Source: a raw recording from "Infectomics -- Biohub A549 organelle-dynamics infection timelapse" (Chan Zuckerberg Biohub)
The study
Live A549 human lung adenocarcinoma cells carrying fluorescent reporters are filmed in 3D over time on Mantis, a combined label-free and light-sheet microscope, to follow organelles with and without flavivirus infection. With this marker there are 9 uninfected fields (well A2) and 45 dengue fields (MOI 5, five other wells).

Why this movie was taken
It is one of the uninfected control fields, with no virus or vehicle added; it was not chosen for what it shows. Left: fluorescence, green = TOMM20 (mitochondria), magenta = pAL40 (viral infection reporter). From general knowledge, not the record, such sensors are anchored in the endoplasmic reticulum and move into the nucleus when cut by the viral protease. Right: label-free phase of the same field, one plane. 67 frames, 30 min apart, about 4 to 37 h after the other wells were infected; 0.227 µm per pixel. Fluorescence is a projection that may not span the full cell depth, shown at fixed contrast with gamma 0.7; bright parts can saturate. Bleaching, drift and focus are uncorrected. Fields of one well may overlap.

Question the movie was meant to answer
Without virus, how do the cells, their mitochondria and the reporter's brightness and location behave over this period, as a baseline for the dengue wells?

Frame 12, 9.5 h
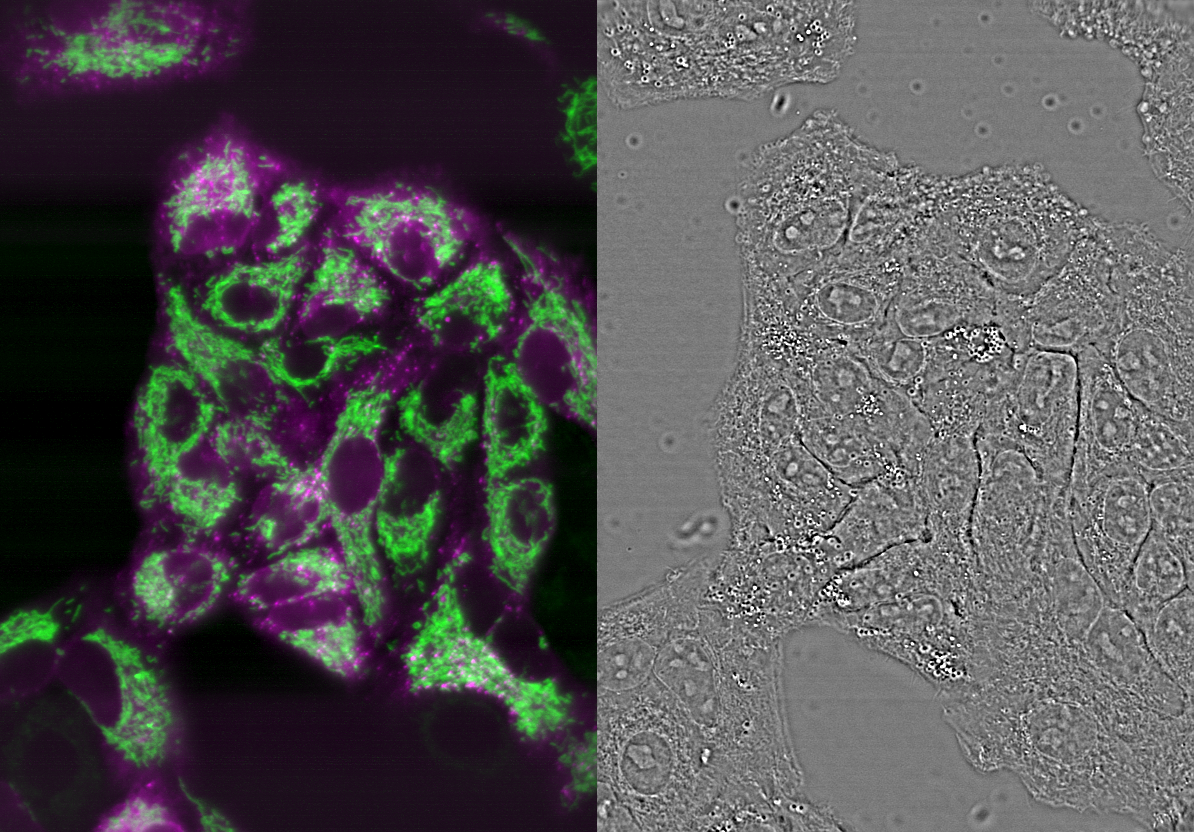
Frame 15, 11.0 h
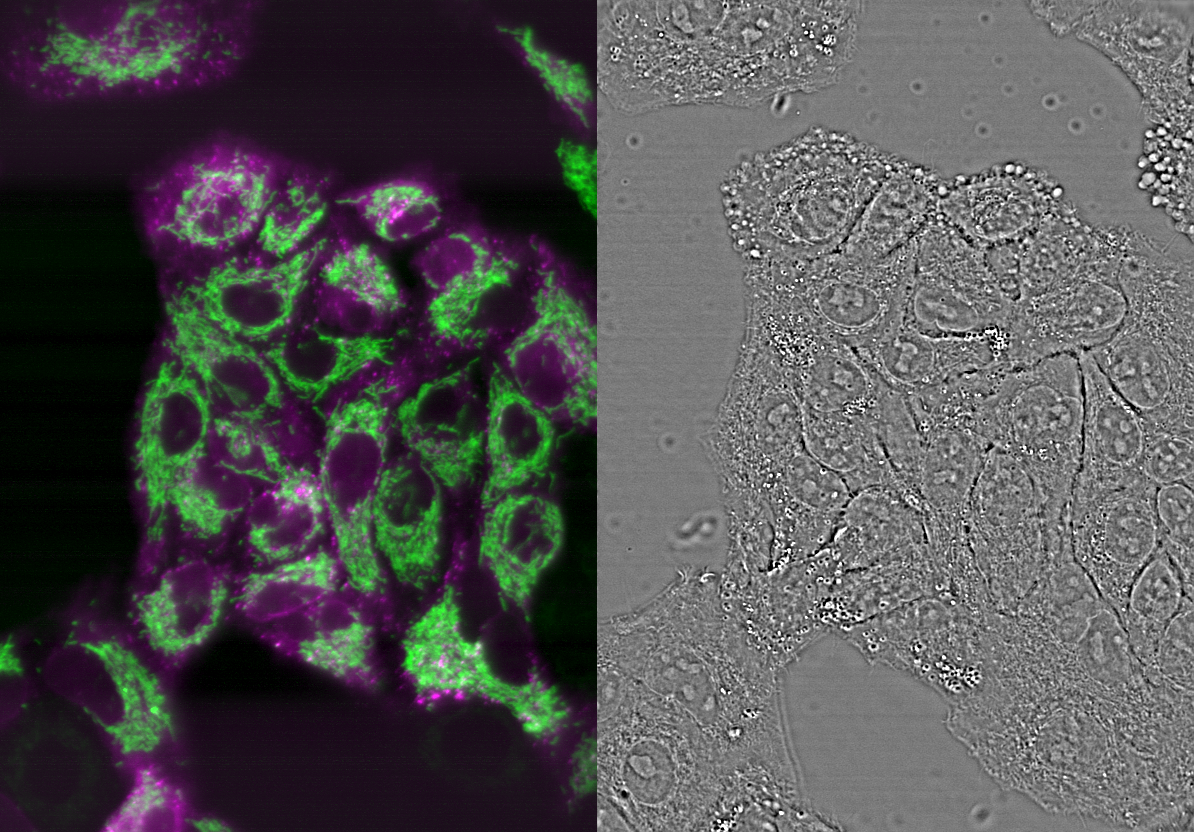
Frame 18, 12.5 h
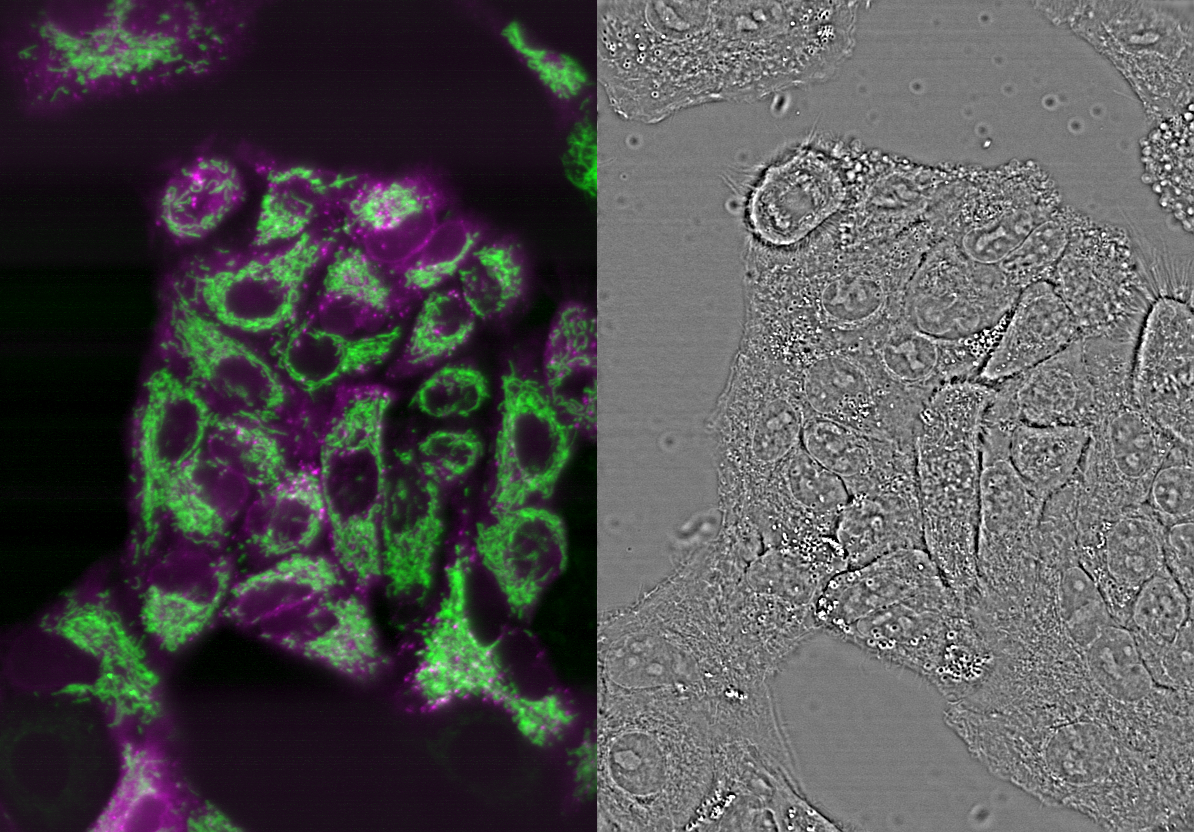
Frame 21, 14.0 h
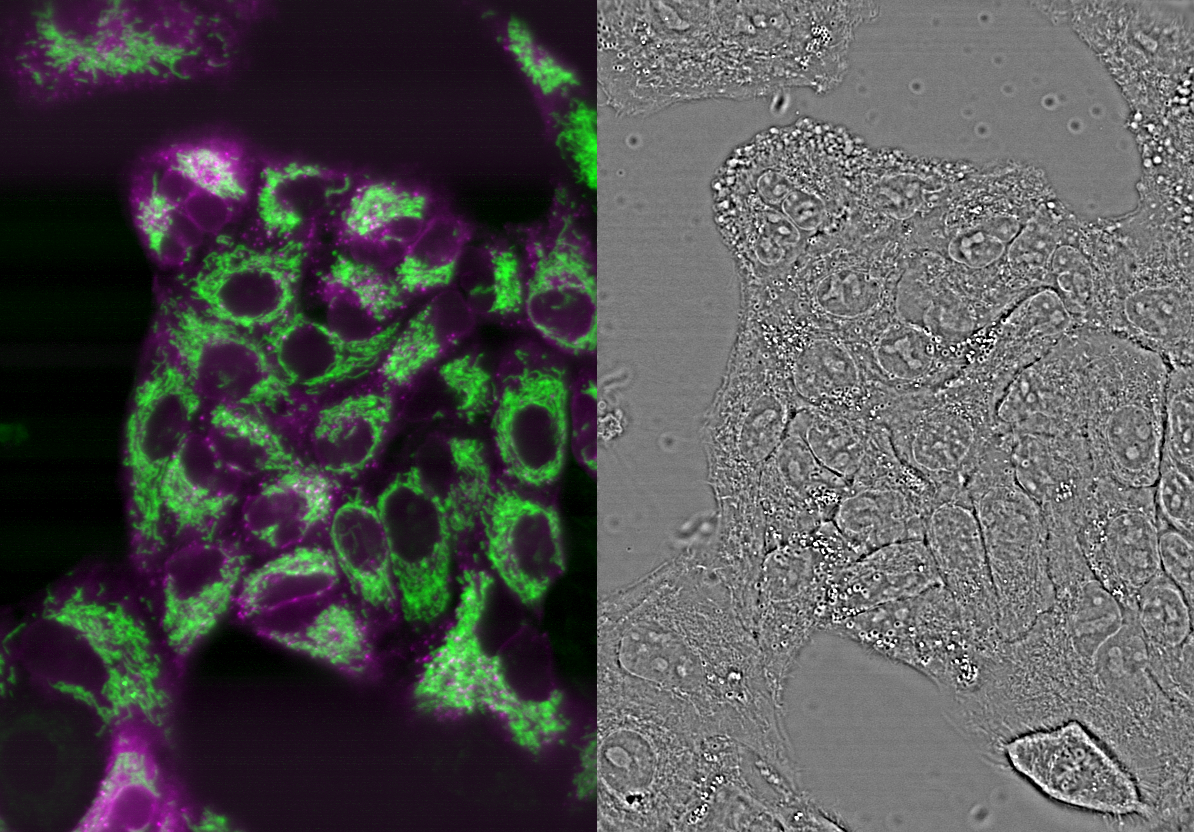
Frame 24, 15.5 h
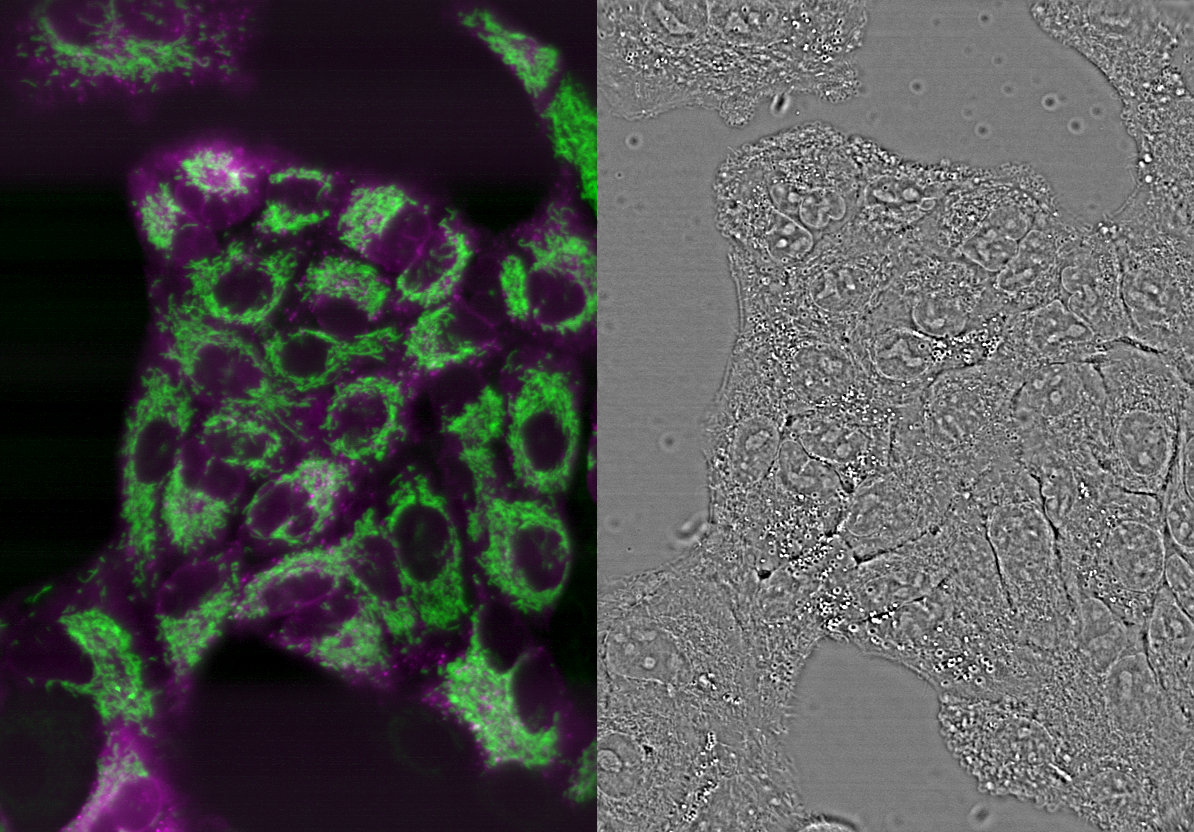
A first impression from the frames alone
Mitochondria often encircle the nucleus before a cell rounds for mitosis. Seen: the upper-edge cell changes from a one-sided TOMM20 cap to an arc around its nucleus by 9.5 h and is a sphere at 10.5 h. The corner cell goes from cap to surround by about 11 to 11.5 h and rounds at 12.5 h. Three later dividers have a ring around a dark nuclear area before rounding (last seen flat at 16, 17 and 28.5 h). The notes treat ring and cap as free interphase rearrangement and do not link the ring to the next division. Inference: a late G2 change in centrosome position, nuclear microtubule anchoring or nuclear volume may spread mitochondria evenly before partition. Against it: some rings are not followed by division (the 18 h daughters hold rings for hours), and the outer-side cell keeps its ring for many hours, so a ring would be at best a weak predictor.

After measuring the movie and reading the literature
Mitochondria more often surround nuclei before cell division
In one well of uninfected lung cancer cells, mitochondria fully surrounded the nucleus in 18 of 27 cells an hour before they rounded up to divide, against 15 of 50 non-dividing cells, but 15 of those 27 already looked that way five hours before, so the ring is a loose sign and its timing is not established.

What went against the claim comes first. Non-dividing nuclei tracked for the same length of time did not change differently from dividers (p = 0.74, only 18 tracked). By masked scoring, dividers had rings in 18 of 27 cases one hour before rounding but already in 15 of 27 five hours before. The tests that would settle cause, a cell-cycle marker, a centrosome marker, 3D data and independent wells, could not be run.

The first reader proposed that mitochondria shift from a one-sided cap to a ring around the nucleus before a cell rounds to divide. In three of the five named cells this is visible. The other two do not support it: one scored as ringed 5 h before and only partly ringed at 1 h, and the large outer cell had held its ring for 14 h. A divider not on the list stayed one-sided to the frame before rounding.

I found roundings in five uninfected movies, followed 27 dividers back 5 h, and marked them and 86 non-dividing nuclei on phase with mitochondria hidden. Five hours before rounding, dividers matched controls in evenness (asymmetry 0.27 in both). In the last hour they were more even (0.21 and 0.20; p = 0.019 and 0.004), and asymmetry fell in 22 of 27 cells. At 1.5 h the difference was not significant. The result survived changes of band and threshold and removal of the named cells. Masked tiles gave full rings in 18 of 27 dividers against 15 of 50 controls (p = 0.003).

So an association is seen in these 27 cells of one well. It is loose: a third of dividers lack a full ring, nearly a third of controls have one, and one movie of four with controls goes the other way. Some one-sided controls open without dividing. One dengue movie was inconclusive.

The projection could have contributed. The nucleus enlarges and the cell begins to retract, and mitochondria at other depths would then project as a ring. Against the largest control nuclei the asymmetry difference is no longer significant (p = 0.16), though coverage still differs (p = 0.019). Half-hour sampling also blurs the last step.

No mechanism was tested. The nearest opened work shows the Golgi, not mitochondria, encircling the nucleus in G2 (PMC7290758). What is left as new is a modest shift of mitochondria timed to rounding in A549 cells. The record has no paper.

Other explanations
1. Chance rearrangement plus regression to the mean (about 25%). For: at least three one-sided controls open within 4-6 h without a division seen (main 205,415; other4 230,455; other2 478,70; by eye, not counted systematically); the tracked-control comparison is null. Against: dividers at -1 h differ from controls in level, not only in change.
2. Geometry in projection (about 15%): the nucleus enlarges (ellipse area 146 to 187 square micrometres) and the cell begins to retract, so mitochondria above, below and beside it can project as a ring. For: the measured effect is clearest at -1 and -0.5 h; with controls of at least 140 square micrometres asymmetry no longer differs (p = 0.16 at -1 h, 0.063 at -0.5 h). Against: coverage still differs there (p = 0.019), and in controls area does not track asymmetry (rho -0.14, p = 0.22).
3. Selection (about 10%): control fields contain crowded or small post-mitotic cells, or dividers were always the better-spread cells. For: masked ring score already high at -5 h (p = 0.049). Against: sector measures at -5 h equal controls (p = 0.86, 0.19).
4. Focus, bleaching or saturation: unlikely. Saturated green pixels were 0.2% or less in the four movies whose values were printed (other5 not shown), and measures are normalised per cell.

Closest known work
Nearest: PMC7290758 (opened, passages). In RPE1 cells the Golgi is compact in G1, spreads along the nuclear envelope in S, largely encircles the nucleus in G2 with the centrosome detached, and regathers at the separated centrosomes in prophase. Same: a compact-to-encircling change before mitosis. Differs: Golgi, other cells, with cell-cycle markers. Left as new: a modest angular shift of mitochondria timed to rounding in A549, one well.
PMC2850381 (opened, passages): BICD2 brings dynein to nuclear pores in G2 and positions nucleus and centrosomes; possible mechanism, no mitochondrial ring in the passages read.
PMC1762426 (opened, passages): interphase mitochondria cluster around the nucleus in liver cells, with fission by mitotic entry; no timed angular measure in the passages read.
PMC3542011 (opened, passages): mitochondria fragment in G2 in HeLa; shape, not position.
PMC13337110 (opened, passages): mitochondria cluster towards centrosomes in prophase; ER remodelling supports even inheritance. Later stage.
PMC4538849 (opened, passages): Miro/Cenp-F spread mitochondria at the end of mitosis. Later stage.
PMC12339001 (not opened; abstract opening): Drp1 and mitochondrial partition in mouse zygotes.

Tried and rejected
A filled-contour detector for rounded cells gave mostly false hits and was replaced by the rim filter. Three candidate dividers were dropped before measurement: two too dim (other2 rounding at 58; other3 rounding at 24), one at the image border (other4 rounding at 23, lower left). Four controls without TOMM20 gave false coverage and were removed. Automatic control tracking kept 18 of 82 nuclei; its asymmetry change was not different from dividers (p = 0.74), with 56% of controls falling. The idea that nuclear size alone sets evenness was not supported in controls (rho -0.14) but is not excluded. The dengue movie had too few clean divisions. Nine searches found no paper reporting a timed mitochondrial ring; they cover only open titles and abstracts. Not possible here: cell-cycle or centrosome marker, 3D stacks, independent uninfected wells.

